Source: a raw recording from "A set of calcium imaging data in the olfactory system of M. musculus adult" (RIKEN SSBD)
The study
The authors use in vivo two-photon GCaMP imaging at several levels of the adult mouse olfactory system (sensory neurons, their axon terminals in glomeruli, mitral/tufted cells) to compare activity during nasal airflow and during odors at several dilutions.

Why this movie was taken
It is one trial of a concentration series that also includes blank trials and a benzaldehyde-containing mixture. The mouse is living and tracheotomized, with artificial sniffing at one cycle per 0.6 s (inferred). Mitral/tufted cells, probably their dendrites in glomeruli (inferred), carry GCaMP3, brighter when calcium rises. Odor: a mixture containing valeraldehyde, 1:300 (read from the file label; proportions unknown). Stimulus times are not recorded; onset is taken as about 55 s, inferred from sampled trials of the series; offset is unknown. Both panels show the same 509 x 24 µm strip. Top: gray fluorescence, lightly smoothed. Bottom: dF/F against the mean of 48-53 s, 4 µm blur: black no change, red +30%, yellow +80%, white +150% or more, blue -25%, cyan -50%. 207 frames, 0.106 s apart, each the mean of 3 scans, cover 48.0-69.8 s of a 73 s recording. There is no motion or bleaching correction, and detector offset is not subtracted.

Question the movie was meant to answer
Does calcium signal in this strip change around the odor period, and if so where, in which direction, when, and with any relation to the sniff cycle?

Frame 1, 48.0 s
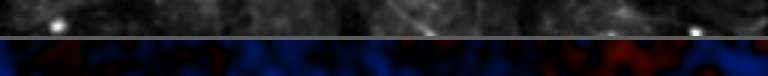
Mitral and tufted cells, the output neurons of the olfactory bulb, each send an apical dendrite into one glomerulus, where it receives glutamate from sensory axons that share one odorant receptor. Spikes and synaptic input let calcium into these dendrites and brighten GCaMP3, while periglomerular and short-axon cells can restrain them through inhibition. The strip probably crosses several glomeruli: grainy patches of neuropil about 45-100 µm wide, the width expected for mouse glomeruli, lie between darker gaps, with a thin oblique process that looks like a dendrite and two compact bright spots that could be somata or dendrites seen end-on.

Artificial sniffing draws air through the nose every 0.6 s, and airflow alone can drive sensory neurons mechanically. The trial asks how the valeraldehyde-containing mixture adds to or suppresses that rhythm, glomerulus by glomerulus.

About 7 s before the presumed odor onset, the dendrites are near rest. The patch toward the end with the second bright spot averages only about 3% above its baseline mean, locally 10%, while most others, including the neuropil in the close-up, sit a few percent below. These differences may reflect sniff phase, spontaneous activity or noise in dim tissue; one frame cannot separate them.

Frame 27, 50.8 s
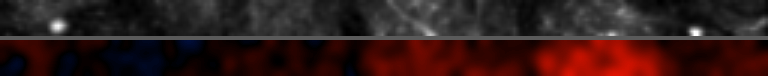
Before any presumed odor, the mitral/tufted dendrites already swing between lower and higher calcium, and neighbouring glomerular territories do so by different amounts. The patch beside the second bright spot dips about 10% below baseline at 49.4 and 49.9 s, then rises in two successive beats, to about +17% at 50.2 s and +20% at 50.8 s, touching baseline between them. The patch crossed by the oblique dendrite rises only about half as far, and the far end around the first bright spot swings about as much, roughly 10% either way in the first beats.

In the oblique-dendrite patch, the raised moments (48.4, 49.0, 49.6, 50.2, 50.8 s) come every 0.6 s, so sniff-driven input from sensory axons is plausible; airflow drives many glomeruli in other rodent preparations (PMC13116878). The patch near the second bright spot adds a slower swell spanning two cycles, so spontaneous bursting or shifting inhibition may contribute. Slight focus shifts could too, though both bright spots hold steady. Odor responses must exceed these pre-odor swings.

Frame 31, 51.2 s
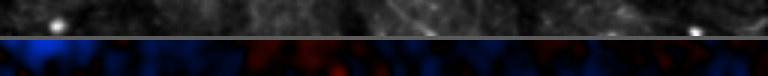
The mitral/tufted dendrites end their pre-odor calcium rise, and neighbouring glomerular territories relax at slightly different speeds. The oblique-dendrite patch is still about 10% up at 50.9 s, is almost at baseline by 51.0 s, and dips slightly below it at 51.1 s. The patch beside the second bright spot holds near +20% at 50.9 s and reaches baseline only by 51.1-51.2 s; a small bright structure at its edge dims with it.

Waning sensory-axon input between sniffs, with calcium pumped out of the dendrites, could produce this fall, and periglomerular inhibition may sharpen it. The drop is rapid for GCaMP3, whose decay often takes several hundred milliseconds, so a slight focus shift may add to it. The 51.1 s low, about half a cycle after 50.8 s, keeps sniff coupling plausible.

The far end around the first bright spot falls to roughly 10-15% below baseline at 51.2 s, although the spot itself stays steady. This is close to the lows it reaches on the same beat, so it needs no special inhibition; its trough simply comes about 0.1 s later than in the oblique-dendrite patch.

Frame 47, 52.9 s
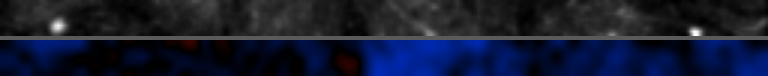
Mitral/tufted dendrites keep the same pre-odor rhythm, calcium signal rising and falling every 0.6 s across all the glomerular territories with much the same amplitude as before. The oblique-dendrite patch is raised at 51.4 s and slightly at 52.0 s, and low at 51.7, 52.2-52.3 and 52.9 s. These lows continue the one at 51.1 s, and in a blank trial of the same series the tissue pulses at the same period, which makes airflow rather than odor the likely driver. The first-bright-spot end follows the same beat.

Coupling differs between glomeruli. The patch near the second bright spot stays just below baseline at the 52.0 s peak, the oblique-dendrite patch barely reaches baseline at 52.6 s before dropping about 13%, and the patch between it and the far end moves only about 5% either way. Airflow-driven receptor input, shaped by periglomerular inhibition, could explain this.

The changes are quick for GCaMP3, so breathing-linked focus shifts, which tracheotomy does not abolish, may contribute. The 52.9 s trough precedes presumed odor onset and is not evidence of odor suppression.

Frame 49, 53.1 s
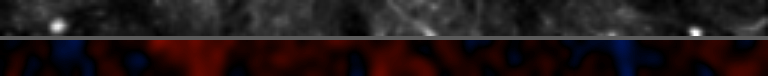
The mitral/tufted dendrites rebound from the trough within about 0.2 s, and neighbouring glomerular territories recover at different times. The territory between the first bright spot and the middle of the strip leads: it is slightly raised at 53.0 s and about 8-10% above baseline at 53.1 s. The oblique-dendrite patch is still about 7% below baseline at 53.0 s, then swings to roughly +5%, and the oblique dendrite itself brightens. The patch near the second bright spot and the first-bright-spot end reach only about baseline.

A new sniff probably drives this rise, since it falls where the 0.6 s beat predicts: airflow-activated sensory axons release glutamate, and calcium enters the dendrites. The 0.1 s stagger could reflect different receptor latencies or inhibition, but it is a single frame, and a breathing-linked focus shift could also brighten several patches together. This still precedes presumed odor onset.

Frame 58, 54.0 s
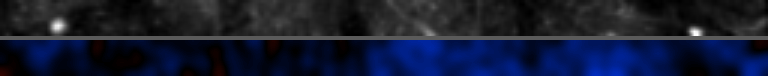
Mitral and tufted dendrites go through more than one further sniff-like cycle, and the glomerular territories fall out of step. The patch near the second bright spot falls first, already about 8% below baseline at 53.3 s while the oblique-dendrite patch and the early-rising territory are still raised. It reaches about -16% at 53.5 s, recovers to baseline by 53.7 s, then sinks to roughly -11% by 54.0 s. The oblique-dendrite patch follows later and more shallowly, with its deepest low, also near -11%, at 54.0 s. The early-rising territory mostly settles around baseline.

The lows near 52.9, 53.5 and 54.0 s keep to the 0.6 s beat. Receptor input probably wanes between sniffs, with periglomerular inhibition perhaps deepening the trough in some glomeruli. The staggered falls argue against one uniform focus shift, but tilted axial motion remains possible, especially as the small bright structure dims without moving sideways and recovery is fast.

These lows still precede presumed odor onset.

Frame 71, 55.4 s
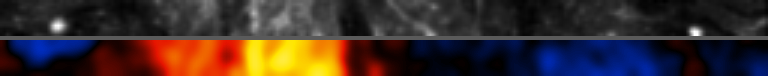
Two neighbouring glomeruli abruptly switch on in sequence, probably as the first odor-laden sniff reaches the nose. At 55.2 s both are near or slightly below baseline. At 55.3 s the one bordering the oblique-dendrite patch is alone in rising, to about +25%; by 55.4 s its mitral/tufted dendrites reach about +75% and its neighbour toward the first bright spot has followed to about +40%. The first responder therefore leads by about 0.1 s. Both far exceed every pre-odor swing, and in a blank trial of the same series neither changes around this time, so odor is the likely trigger.

Sensory axons whose receptors bind a component of the mixture probably release glutamate together, depolarizing each glomerulus's dendrites and drawing in calcium. The sharp edge at the dark gap fits one receptor input per glomerulus. A focus shift is unlikely, because the oblique dendrite and both bright spots barely change.

The oblique-dendrite patch stays near baseline. The patch near the second bright spot, low at 54.0-54.8 s and slightly raised at 55.0 s, is about 11% down again, as is the first-bright-spot end. Lateral inhibition is possible, but these dips are no deeper than pre-odor ones.

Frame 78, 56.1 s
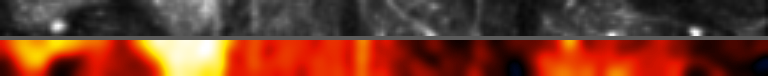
The odor response now spreads through a sequence of glomeruli with different time courses. In the first responder, beside the oblique-dendrite patch, mitral/tufted dendrites peak near +80% at 55.5 s, hold a shoulder near +70% at 55.8 s, and sag to about +35% by 56.1 s. Their neighbour keeps climbing, to about +125% on average by 55.9-56.1 s, nearer +150% in its core. The first-bright-spot end, near baseline at 55.6 s, rises from 55.7 s and approaches +60%, while the spot itself barely changes.

Different receptor affinities or odor arrival times could set these latencies; receptor adaptation or periglomerular inhibition could end the early response while input continues elsewhere.

The oblique-dendrite patch and the patch near the second bright spot both sit about 11% down until 55.9 s. By 56.1 s they reach roughly +15% and +35%, so a second odor sniff probably recruits them. Both had missed most of the rise due on the first sniff, which hints at transient inhibition. The dim tissue beyond the second bright spot also nearly misses that beat, however, so a brief change in airflow is an alternative, and neither dip exceeds the pre-odor troughs.

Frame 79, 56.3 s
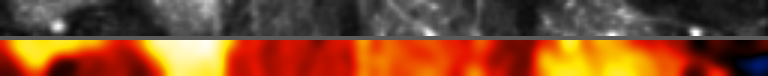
The second odor-laden sniff now recruits the late glomeruli in earnest, while the first responder continues to wane. Within about 0.1 s, mitral/tufted dendrites in the patch near the second bright spot climb from roughly +35% to +70%. The oblique-dendrite patch rises from about +15% to just over +40%, and the oblique dendrite brightens with it. Both now clearly exceed their pre-odor swings, so focus alone is an unlikely cause.

Part of this rise may not be odor. In a blank trial of the same series these two glomeruli also brighten just after 55.5 s, to roughly +50% and +40-50% at most, perhaps from a change in airflow or residual odor at valve switching; the two early glomeruli do not. Weak odorant binding or early inhibition may also have delayed them.

The first responder drops to about +25% between rising or sustained neighbours, so its loss is local: receptor adaptation or periglomerular inhibition probably outweighs the new sniff. Its strongest neighbour holds near +120%, and the first-bright-spot end rises to about +70%.

The dim tissue beyond the second bright spot stays near baseline; its farthest corner dips no more than its usual noise.

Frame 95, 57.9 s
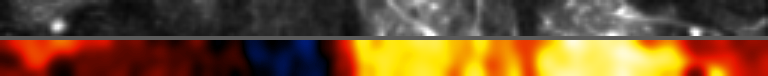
The response changes hands between glomeruli: the early ones shut off while the late ones build, sniff by sniff. In the strongest early glomerulus, next to the first responder, mitral/tufted dendrites hold near +110% to 56.6 s, then fall to about +10% by 57.9 s. The fall halves roughly every 0.4 s and pauses at about 57.1 and 57.6 s, one cycle apart, so weakening sniff input probably still arrives while calcium clearance and GCaMP3 decay shape the slope.

The first responder reaches baseline by about 57.0 s and slips only some 5% below it by 57.9 s. It also loses its 0.6 s beat, so airflow-driven input may have ceased or been blocked there.

The oblique-dendrite patch climbs in sniff steps, peaking near +50, +85 and +100% at 56.4, 57.0 and 57.5 s with dips between; the patch near the second bright spot peaks near +90, +120 and +125%, and its thin process brightens too. Odor therefore probably still arrives, making receptor adaptation or inhibition likelier than odor offset for the early losses. The first-bright-spot end pulses down to about +35%, while tissue beyond the second bright spot begins a slower rise.

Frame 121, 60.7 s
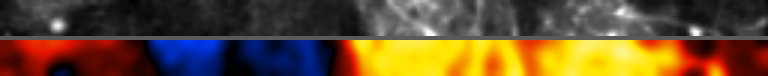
The glomeruli now settle into opposite states. In the strongest early one, mitral/tufted dendrites pass below baseline at about 58.2 s and sink slowly to near -15% by 60.7 s; the first responder sits about 5-8% down. Both have almost lost the sniff rhythm, which a blank trial keeps without any sinking. Calcium clearance alone would stop at baseline, so loss of airflow-driven input in adapted or blocked axons, or sustained inhibition, is probable.

The two late glomeruli are strongly sniff-modulated. The oblique-dendrite patch swings between about +70% and +100% each cycle, with lows near 57.8, 58.5, 59.0, 59.7 and 60.3 s. The patch near the second bright spot swings similarly but declines, its peaks falling from about +128% at 58.2 s to +96% at 60.5 s. The first-bright-spot end pulses with them. Each sniff therefore probably still delivers odor.

Tissue beyond the second bright spot rises to pulses near +30%, at 57.9, 58.5, 59.1, 59.7 and 60.3 s, opposite the late glomeruli. It keeps its pre-odor sniff phase; the excited glomeruli have moved 0.15-0.2 s later. An odor-driven phase shift therefore explains the opposition better than reciprocal inhibition.

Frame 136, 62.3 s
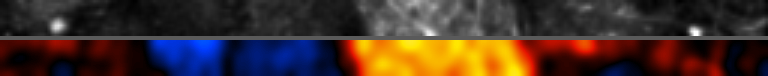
The two late glomeruli, which had risen and fallen together, now part ways. Both dip to about +65% at 60.9 s, one cycle after the 60.3 s low, and rebound to about +90% by 61.1-61.2 s, so mitral/tufted dendrites still receive a sniff-timed drive. The patch near the second bright spot then falls continuously, to about +50% at 61.5 s and +30% at 62.0 s with only a brief pause near 61.8 s, and is close to baseline by 62.3 s, its thin process dimming too. The oblique-dendrite patch instead skips the low due near 61.5 s, reaching about +98%, and eases to roughly +65% by 62.3 s.

Odor is probably leaving. In other trials of the same series, including the blank, responses end around 61.5-62 s, which points to a common valve or airflow change rather than adaptation of one receptor. Weaker-binding receptors may lose odor first.

The first-bright-spot end still pulses, with highs near 61.2 and 61.8 s. Tissue beyond the second bright spot brightens at 60.9 and 61.5 s, then loses its raised level by 62.3 s. Both early glomeruli stay suppressed.

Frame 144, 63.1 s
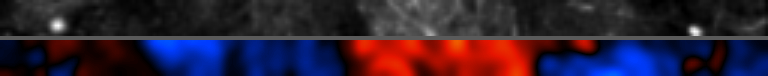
The glomerulus near the second bright spot now follows the early ones from excitation into suppression. Its mitral/tufted dendrites cross baseline at about 62.4-62.5 s and sink to roughly -11% on average by 63.1 s, about -20% on the side toward that spot, with almost none of the 0.6 s beat it had before odor. Calcium clearance cannot carry signal below baseline, so lost airflow-driven input, periglomerular inhibition or a post-spiking hyperpolarization probably contributes. A small bright structure at its edge is still about +25% at 63.1 s and fading, so it may belong to a different cell or glomerulus.

The oblique-dendrite patch loses drive more slowly: it dips from about +65% to +40% at 62.6 s, rebounds to +50% by 62.8 s, then eases to about +25%. Weakening sniff input, as odor is probably cleared, fits better than abrupt shut-off. Other trials of the series end together just before this, which favours odor offset over receptor adaptation alone.

The first-bright-spot end still pulses at 62.4 and 63.0 s, continuing the 0.6 s series from 61.2 and 61.8 s, so airflow probably persists. Both early glomeruli remain suppressed.

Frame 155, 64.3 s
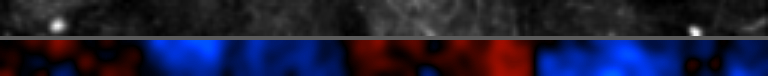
The oblique-dendrite glomerulus, the last still clearly excited, loses its drive in sniff-timed pulses. Its mitral/tufted dendrites peak near +33% at 63.4 s, fall to about +11% at 63.8 s, rebound to +27% at 64.0 s, then drop to about +5% at 64.3 s. The lows continue the 0.6 s beat, so each sniff probably still drives the sensory axons, but more weakly, as expected if residual odor is being cleared. The side toward the second bright spot fades more slowly and still keeps about +15%, so it may be a separate glomerulus or subregion.

The glomerulus near the second bright spot and both early ones stay below baseline without rebounding, at about -17, -19 and -10%, so suppression outlasts excitation. The small bright structure beside the former finally fades to baseline, probably a slower decay.

The first-bright-spot end shows only small highs near 63.6 and 64.2 s. Tissue beyond the second bright spot peaks weakly at 63.3 and 63.9 s, now only about 0.1 s ahead of the oblique-dendrite patch instead of opposite to it. As odor drive weakens, that glomerulus is returning toward its pre-odor sniff phase.

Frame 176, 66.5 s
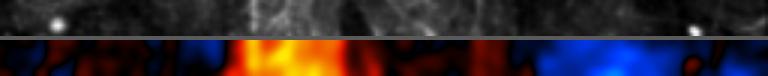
The first responder reactivates after about eight seconds of suppression, growing with each sniff. Its mitral/tufted dendrites are still slightly below baseline at 65.0 s; at 65.3-65.4 s a few thin processes brighten first, lifting the average to about +10%, probably the dendrites of one or a few cells. The next pulse, at 65.9 s, reaches about +36% and spans the glomerulus, and after a dip to +15% at 66.2 s a third reaches about +60% at 66.5 s, roughly three quarters of its first peak. The 0.6 s steps point to airflow- or odor-driven sensory input recruiting more dendrites each cycle.

Excitation stops at the glomerular border and the bright spots hold steady, so focus is an unlikely cause. Responses in other trials of the series end by about 62 s, so this begins some 3-4 s after the probable odor offset, late for a simple rebound from inhibition. Falling odor concentration that lets adapted or blocked sensory axons fire again is more plausible, though not shown.

The strongest early neighbour recovers from about -19% to near baseline. The glomerulus near the second bright spot stays near -20%, so release is not general. The oblique-dendrite patch pulses weakly around slightly above baseline.

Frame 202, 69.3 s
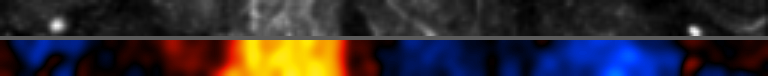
The first responder's late excitation now outgrows its original odor response, one sniff at a time. Its mitral/tufted dendrites peak at about +87% at 67.2 s, +103% at 67.7 s, +124% at 68.3 s and +132% at 69.0 s, with lows between them also rising, from about +40% at 67.5 s to +75% at 69.3 s. Each pulse repeats the 0.6 s beat it had lost during suppression. Such growth over many cycles makes a brief post-inhibitory rebound insufficient; renewed sensory-axon firing seems likelier, perhaps as falling odor concentration relieves adaptation or firing block. High-concentration trials of the series do not show this recovery, or only begin it near 69 s, which fits but does not prove that idea.

Its strongest early neighbour follows about 0.1 s later in each cycle and far more weakly, its pulses growing from about +10% at 67.3 s to +30% at 69.1 s and returning near baseline between them. Both early glomeruli have therefore escaped suppression, in their onset order.

The oblique-dendrite patch slips to between baseline and about 10% below it. Lateral inhibition is possible, but the dip is within pre-odor range. The glomerulus near the second bright spot stays near -20%, so recovery remains glomerulus-specific.

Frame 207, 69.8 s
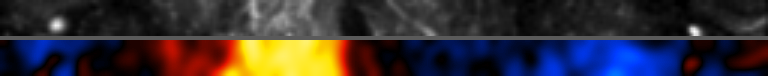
The first responder completes another sniff-timed burst, so airflow probably still drives its sensory axons. Its mitral/tufted dendrites climb from about +75% at 69.3 s to nearly +140% at 69.5-69.6 s, the largest pulse so far, then fall to about +90% by 69.8 s, one cycle overall. The strongest early neighbour pulses far more weakly, to about +30% at 69.6 s. Its rise lags slightly, as at odor onset, which could reflect receptor latency or inhibition.

Tissue beyond the second bright spot dims slightly as these glomeruli peak, but it has kept the same sniff phase since before odor, so this is a difference in timing rather than evidence of inhibition. The glomerular border stays sharp and the bright spots steady, so focus cannot explain the excitation.

The glomerulus near the second bright spot stays near -20%, and the oblique-dendrite patch hovers at or slightly below baseline. The recording thus ends with early glomeruli active and late ones quiet or suppressed, a reversal of the mid-response pattern. The movie does not report sensory-axon firing or inhibition, so relief from adaptation or block and release from inhibition both remain possible.

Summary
Mitral/tufted dendrites gather input from one receptor type per glomerulus, and local interneurons can restrain them. Before the presumed odor, calcium signal swung by roughly 5-20% on a 0.6 s beat, also present in a blank trial and so probably from airflow. At 55.3 s one glomerulus switched on, and its neighbour followed 0.1 s later. The first responder peaked near +80% at 55.5 s and was at baseline by 57.0 s; its neighbour averaged about +125% at 56 s, then sank to about -15 to -20%. The oblique-dendrite glomerulus and the one near the second bright spot joined about one sniff later, pulsing with each sniff to peaks of +100-125%. The latter collapsed from 61.3 s and fell below baseline at 62.4 s, while the former faded in sniff-timed pulses. From 65.3 s the first responder reactivated in growing sniff pulses, nearing +140% at 69.5 s as its neighbour weakly followed. Receptor adaptation, inhibition and falling odor concentration could shape this sequence; the movie cannot separate them.

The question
Yes, calcium signal changes around the presumed odor onset, and where and when can be stated. The two early glomeruli rise at 55.3-55.4 s and do not respond in the blank, so their change is odor-related. The oblique-dendrite glomerulus, the one near the second bright spot and the first-bright-spot end also rise in the blank, up to about +50, +50 and +20%, so only the excess here is odor-related. Direction depends on glomerulus and time: by 63.1 s only the oblique-dendrite glomerulus is clearly excited and three others are suppressed; at 69.8 s the first responder is active and the late ones are quiet or suppressed. Sniff coupling is present throughout, is almost lost in suppressed glomeruli, and shifts 0.15-0.2 s later in the excited ones. Offset is not recorded, but other trials of the series, including the blank, end together near 61.5-62 s. Without a sniff trace, absolute phase remains unknown.

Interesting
1. The first responder reactivates from 65.3 s, some 3-4 s after the probable offset, and grows sniff by sniff beyond its original response. Falling odor may relieve adaptation or firing block in its sensory axons, or inhibition may lift. With 1:8100 benzaldehyde mixture this glomerulus pulses throughout odor; with 1:100 valeraldehyde mixture it fires briefly and does not return, so concentration probably matters. The event is certain in this trial, its cause a guess. Peripheral adaptation explains glomerular habituation in other mice (PMC4585128). Record odor concentration, vary odor duration and image sensory terminals in the same glomeruli.

2. Excitation gives way to signal below baseline in three glomeruli, with loss of the 0.6 s beat: two during odor, one after its probable end. The blank shows no comparable drop, so bleaching is unlikely. Lost airflow-driven input or inhibition could explain it; inhibition has been proposed to limit high-affinity glomeruli at high concentration (PMC11908152). I am confident of the suppression, less of the mechanism. Repeat trials, stop airflow after odor, and block GABA receptors locally.

3. During odor the excited glomeruli pulse later in the sniff cycle, while tissue beyond the second bright spot keeps its pre-odor phase and so appears to pulse opposite to them. The oblique-dendrite glomerulus shows a similar delay in the 1:100 valeraldehyde and 1:300 benzaldehyde trials but not in the blank. Odor may shift the timing of airflow-driven activity; slow GCaMP3 and unknown sniff phase limit confidence. Test with a sniff record, a faster indicator and a calcium-insensitive red marker.

